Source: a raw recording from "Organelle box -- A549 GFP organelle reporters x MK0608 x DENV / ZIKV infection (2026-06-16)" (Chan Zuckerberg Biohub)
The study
Live A549 human lung adenocarcinoma cells carrying one GFP organelle marker and one mCherry virus reporter were filmed in 3D on a spinning-disk confocal, uninfected or infected with dengue or Zika virus, with MK-0608 (an inhibitor of viral genome replication) or its solvent DMSO.

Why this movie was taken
It is one of 16 fields of Zika-infected, DMSO-treated cells (well C4) with this marker; companion wells are uninfected with DMSO, uninfected with 30 µM MK-0608, and infected with MK-0608. Fields of one well may overlap and are not independent replicates. Top left: GFP-SEC61B, an endoplasmic reticulum (ER) marker, maximum projection that may not span the whole cell depth. Top right: label-free phase, one plane. Bottom left: mCherry pAL17, a Zika translocation sensor; from general knowledge, such sensors are ER-anchored and designed to enter the nucleus when cut by viral protease. Bottom right: merge, GFP green, mCherry magenta. Only 4 frames, at 0, 6, 12 and 18 h after the first; filming began a few hours after virus addition (exact time and dose not given). 0.353 µm per pixel. Gamma 0.7; bright parts may saturate. No bleaching, drift or focus correction. Cells may move, divide or detach unseen between frames.

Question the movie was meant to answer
Do the ER marker, the sensor's location and the cells' appearance change over 18 h in this infected, vehicle-treated well, and if so when and in which cells?

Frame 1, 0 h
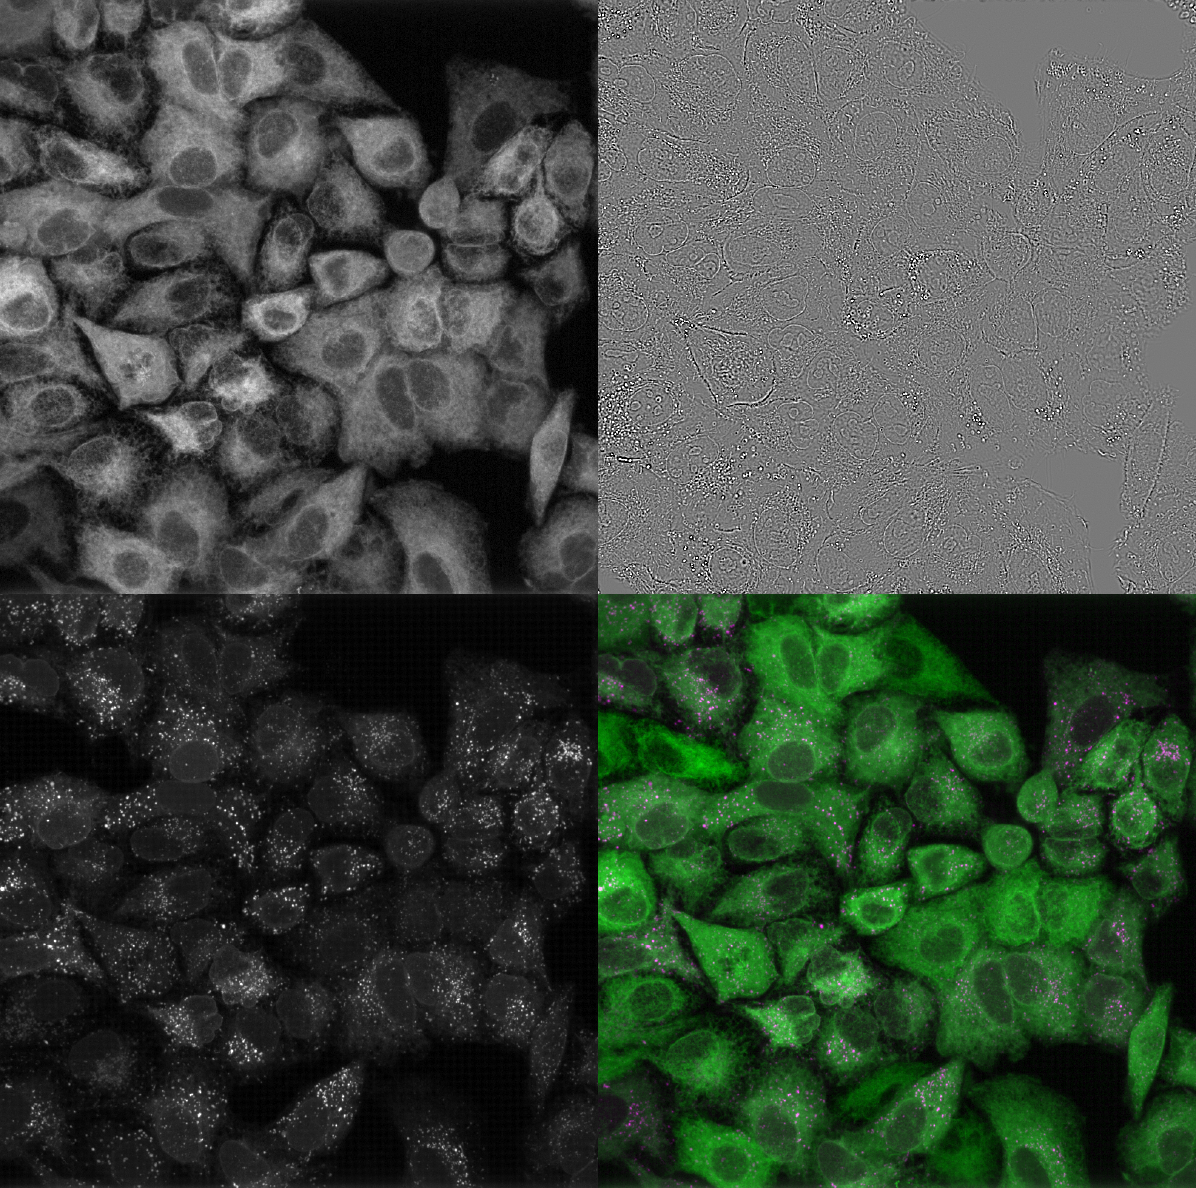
These are A549 lung epithelial cells whose ER, marked by the translocon subunit SEC61B, runs as one membrane system from the nuclear envelope through perinuclear sheets to peripheral tubules. Zika virus depends on this organelle: from other work, its polyprotein is made and inserted at the ER, the viral NS2B-NS3 protease cuts it there, and genomes replicate in pockets of remodelled ER membrane. The sensor should turn that protease activity into nuclear mCherry. With only DMSO present, replication is free to proceed.

Most cells are still spread and joined in a sheet, with SEC61B outlining dark nuclei and extending as a fine reticulum to thin cell margins. Marker level varies between neighbours, probably reflecting differences in expression and cell thickness. A few compact, bright cells and some indented nuclei are already present, but they cannot be called infected from shape alone.

The sensor sits mainly in cytoplasmic puncta over a dim haze, with faint rims or weak fill at some nuclei and no strong nuclear accumulation. The puncta may be aggregates or lysosomal mCherry, since an evenly ER-anchored protein should look reticular. The weak nuclear signal could be background or out-of-focus cytoplasm, so this is an early baseline without clear evidence of widespread protease activity.

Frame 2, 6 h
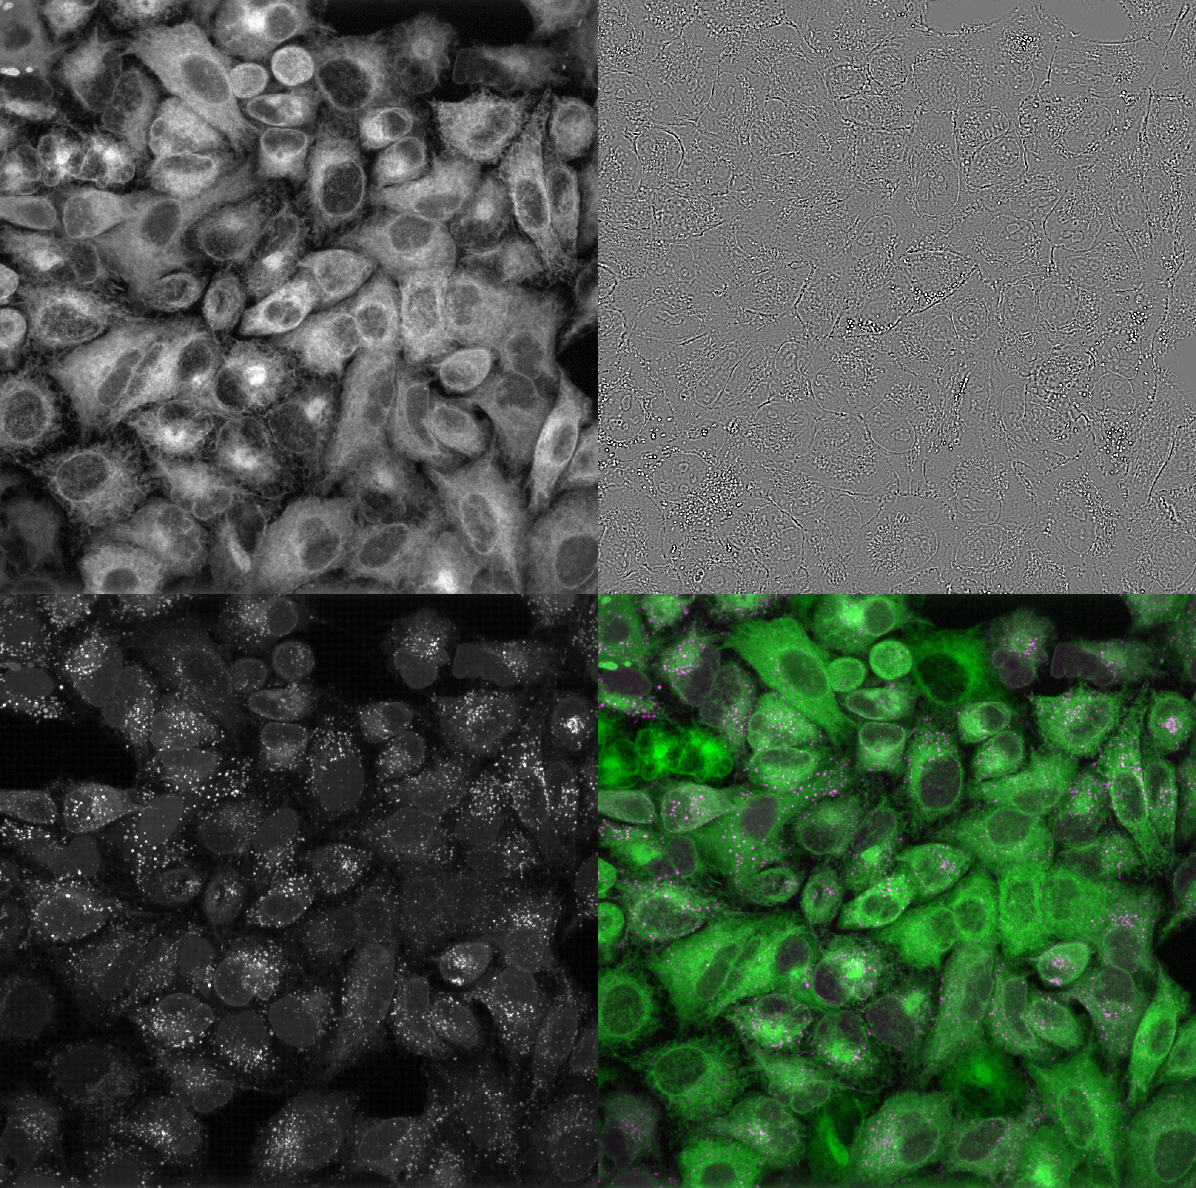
The ER is reorganising in a subset of cells. SEC61B is now concentrated in a compact mass beside the nucleus, often against an indented nuclear edge, while the rest of the network thins to a loose peripheral reticulum. A few cells already had a bright perinuclear patch at 0 h; now many do, especially in the left and lower parts of the sheet, while neighbours keep an even ER. Uninfected cells gain no such masses over the same six hours. This fits Zika replication compartments, which in other work concentrate ER beside the nucleus, together with viral proteins and double-stranded RNA, and leave the remaining network sparser [PMC10754076]. The mass probably presses on the nucleus and indents it. Local cell thickness could add to the brightness in projection.

The sensor has shifted only modestly: the typical nucleus rises from about 1.4 to 1.8 times the mCherry of the cytoplasm around it, and several nuclei beside an ER mass show a smooth, weak fill. Viral protease is probably beginning to release the reporter. The evidence in any one cell is weak, because a minority of uninfected nuclei look just as filled, some filled nuclei here lack an ER mass, and puncta still dominate.

Cells have also moved and spread into much of the open space, so the sheet is not collapsing. A few rounded cells could be dividing or dying.

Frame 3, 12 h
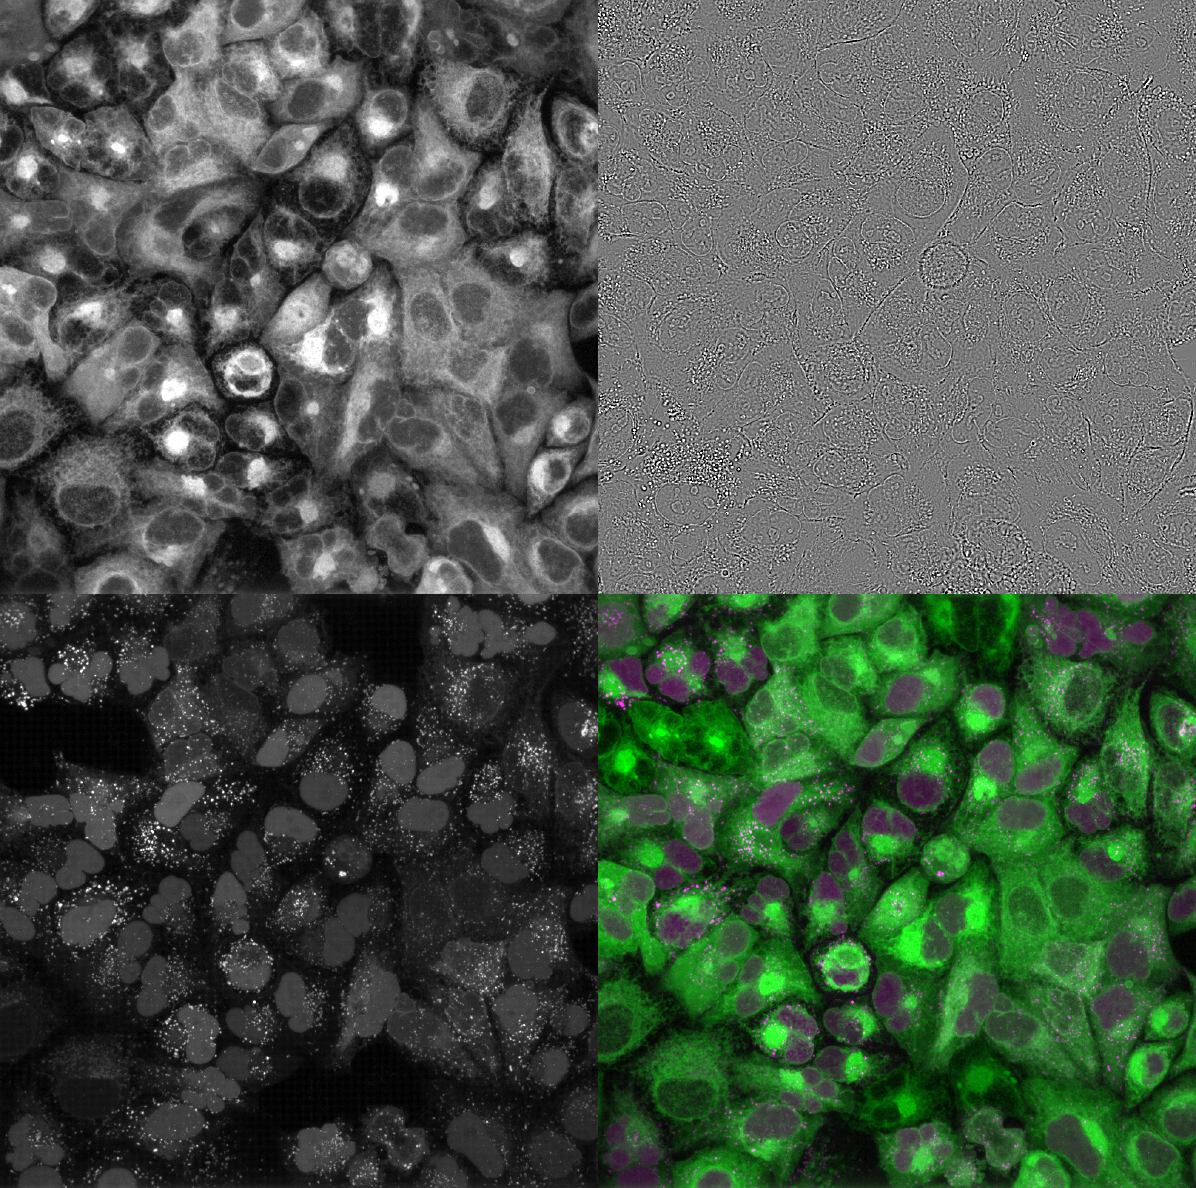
Viral protease activity now appears widespread. Many nuclei that were dim at 6 h are filled with smooth mCherry, typically three to four times the surrounding cytoplasm, as expected if NS2B-NS3 cuts the sensor free of the ER; a similar ER-anchored reporter enters the nucleus when Zika protease is expressed [PMC9640912]. The faint cytoplasmic haze dims around many of these nuclei as they fill, which suggests that the releasable ER pool is being drained. Puncta persist in many of the same cells, so much of that pool probably isn't available to the protease. Uninfected cells show neither the strong fill nor the loss of haze.

ER reorganisation has spread and intensified. SEC61B forms dense masses beside many filled nuclei, often indented or lobed around them, while the surrounding network is sparse. This strengthens the replication-factory interpretation, though SEC61B alone cannot show viral RNA synthesis. Some filled nuclei still sit in cells with fairly even ER, suggesting that detectable cleavage can precede ER collapse. Conversely, a cluster at the left edge and a few cells elsewhere have ER masses but almost no mCherry anywhere; they probably lack the sensor, so dark nuclei don't rule out infection.

Infection looks uneven: a few neighbours keep an even ER and dark nuclei. Two cells are rounded and another, at the lower edge, has retracted beside small blebs, a possible first sign of damage, but the sheet remains largely attached.

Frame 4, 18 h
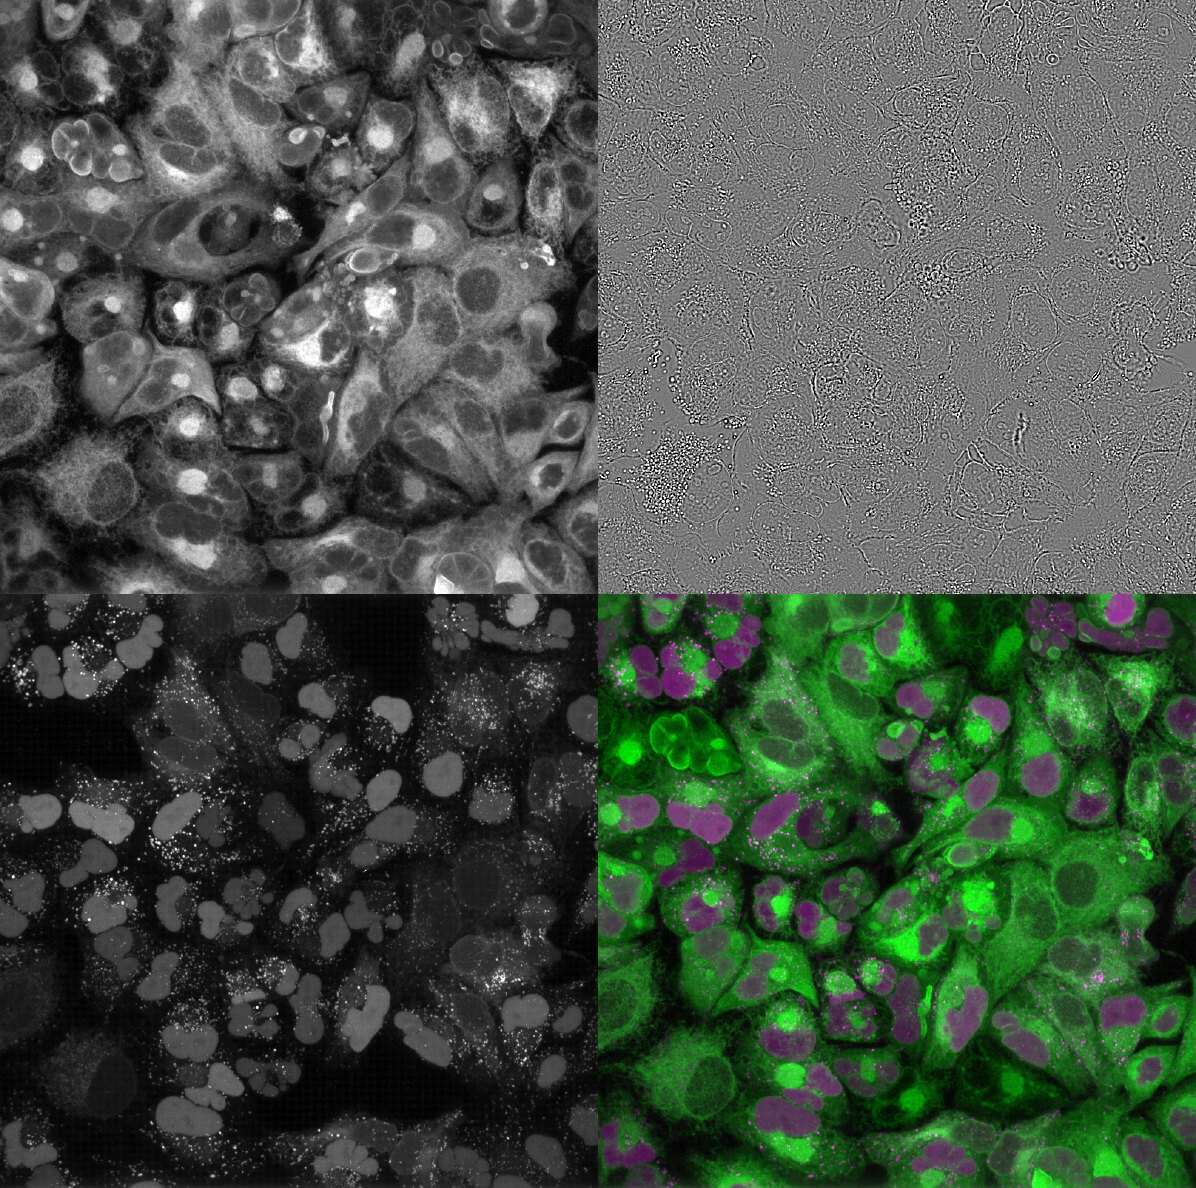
The changes seen at 12 h are consolidating. Many SEC61B masses that were irregular are now compact, somewhat rounder bodies set in nuclear notches or between lobes, suggesting that remodelled ER is condensing. They are no more numerous or brighter, though bleaching or focus could hide a gain.

Nuclear mCherry is stronger in many cells, now typically about six times the surrounding cytoplasm, whose haze has almost gone around the brightest nuclei. This is consistent with continued sensor cleavage and import, while puncta remain. Numerous nuclei are strongly lobed or appear as clusters of lobes, probably through pressure from the ER mass, although failed division or fragmentation could contribute and some uninfected nuclei are lobed too. Smooth mCherry filling many lobes suggests their envelopes still retain the reporter.

Damage is more evident: blebs and bright ER fragments appear among central cells, probably early death, and a few cells carry thin, intensely SEC61B-rich rings or rods. The two rounded cells are no longer recognisable, their fate unseen, but most of the sheet remains attached. A few broad cells, at lower left and right of centre, still have even ER and dark nuclei; weak sensor there means infection can't be excluded.

Uninfected cells over the same 18 h develop neither strongly filled nuclei nor a growing population of compact ER masses, so culture time and reporter expression alone do not explain these changes.

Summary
Zika virus builds its proteins and replication sites on the host ER, so infection should show up as reorganised SEC61B and, once viral protease cuts the sensor, as nuclear mCherry. At 0 h most A549 cells had an evenly spread ER and a sensor held mainly in cytoplasmic puncta, with only a few bright perinuclear ER patches. By 6 h a subset had gathered ER beside indented nuclei, but nuclear mCherry had risen only slightly. By 12 h both changes were widespread: dense ER masses lay against notched or lobed nuclei, peripheral ER had thinned, many nuclei were filled with sensor, and the cytoplasmic haze of sensor was dimming. By 18 h many masses were compact and rounder, nuclear mCherry was stronger, and lobed nuclei were common. Retraction beside blebs at 12 h, then more blebs and bright fragments at 18 h, suggested that some cells were dying, yet most of the sheet stayed attached. Some cells kept even ER and dark nuclei, so the response was uneven. Together this fits advancing Zika replication, but the movie detects no viral RNA.

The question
Yes, all three changed. ER masses appear in a subset at 6 h, become widespread at 12 h and are most compact at 18 h. Nuclei holding more than twice the mCherry of their surroundings numbered about 1, 3, 36 and 46 at 0, 6, 12 and 18 h (automatic counts, which miss faint fills). Nuclear lobing follows a similar course; signs of death are limited and clearest at 18 h. A second field of this well behaved alike. One uninfected DMSO field and one uninfected MK-0608 field never exceeded three such nuclei and gained no lasting rise in compact ER masses, so the changes go with infection rather than culture time or reporter expression. One infected MK-0608 field changed later and less strongly (about 0, 1, 4 and 33 nuclei), as if replication were delayed rather than abolished. MK-0608 inhibits Zika replication in other work [PMC4862633]. With one field per comparison well, the size of the drug effect is uncertain. Individual cells remain only partly resolved: six-hour gaps make tracking uncertain, and sensor-poor cells cannot report protease.

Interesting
1. Cells at the left edge (6–18 h), and a few elsewhere at 12 h, form ER masses with almost no mCherry; the left-edge cells also have lobed nuclei. Sensor expression is therefore probably not required for ER collapse. Confidence is moderate, because low sensor levels could escape detection. Staining for NS3 and double-stranded RNA, or infecting a sensor-free line, would test this.

2. ER masses become somewhat rounder between 12 and 18 h without becoming brighter or more numerous. They may be condensed viral membranes. Stacked ER promoted by the GFP tag alone is less likely, since uninfected cells with the same tag do not build up such bodies, but infection could act together with the tag. Confidence in the shape change is moderate, in its cause low. Correlative electron microscopy, FRAP and untagged ER staining could separate these.

3. Sensor haze disappears around filled nuclei while puncta persist, and some filled nuclei lie in cells with fairly even ER. Uninfected cells have puncta too, so these are not made by infection; they may be a protease-inaccessible, perhaps lysosomal, pool. Cleavage may precede visible ER collapse. Confidence is moderate for the pattern, low for the order. LAMP1 staining, an uncleavable sensor and 15–30 min imaging would test both.

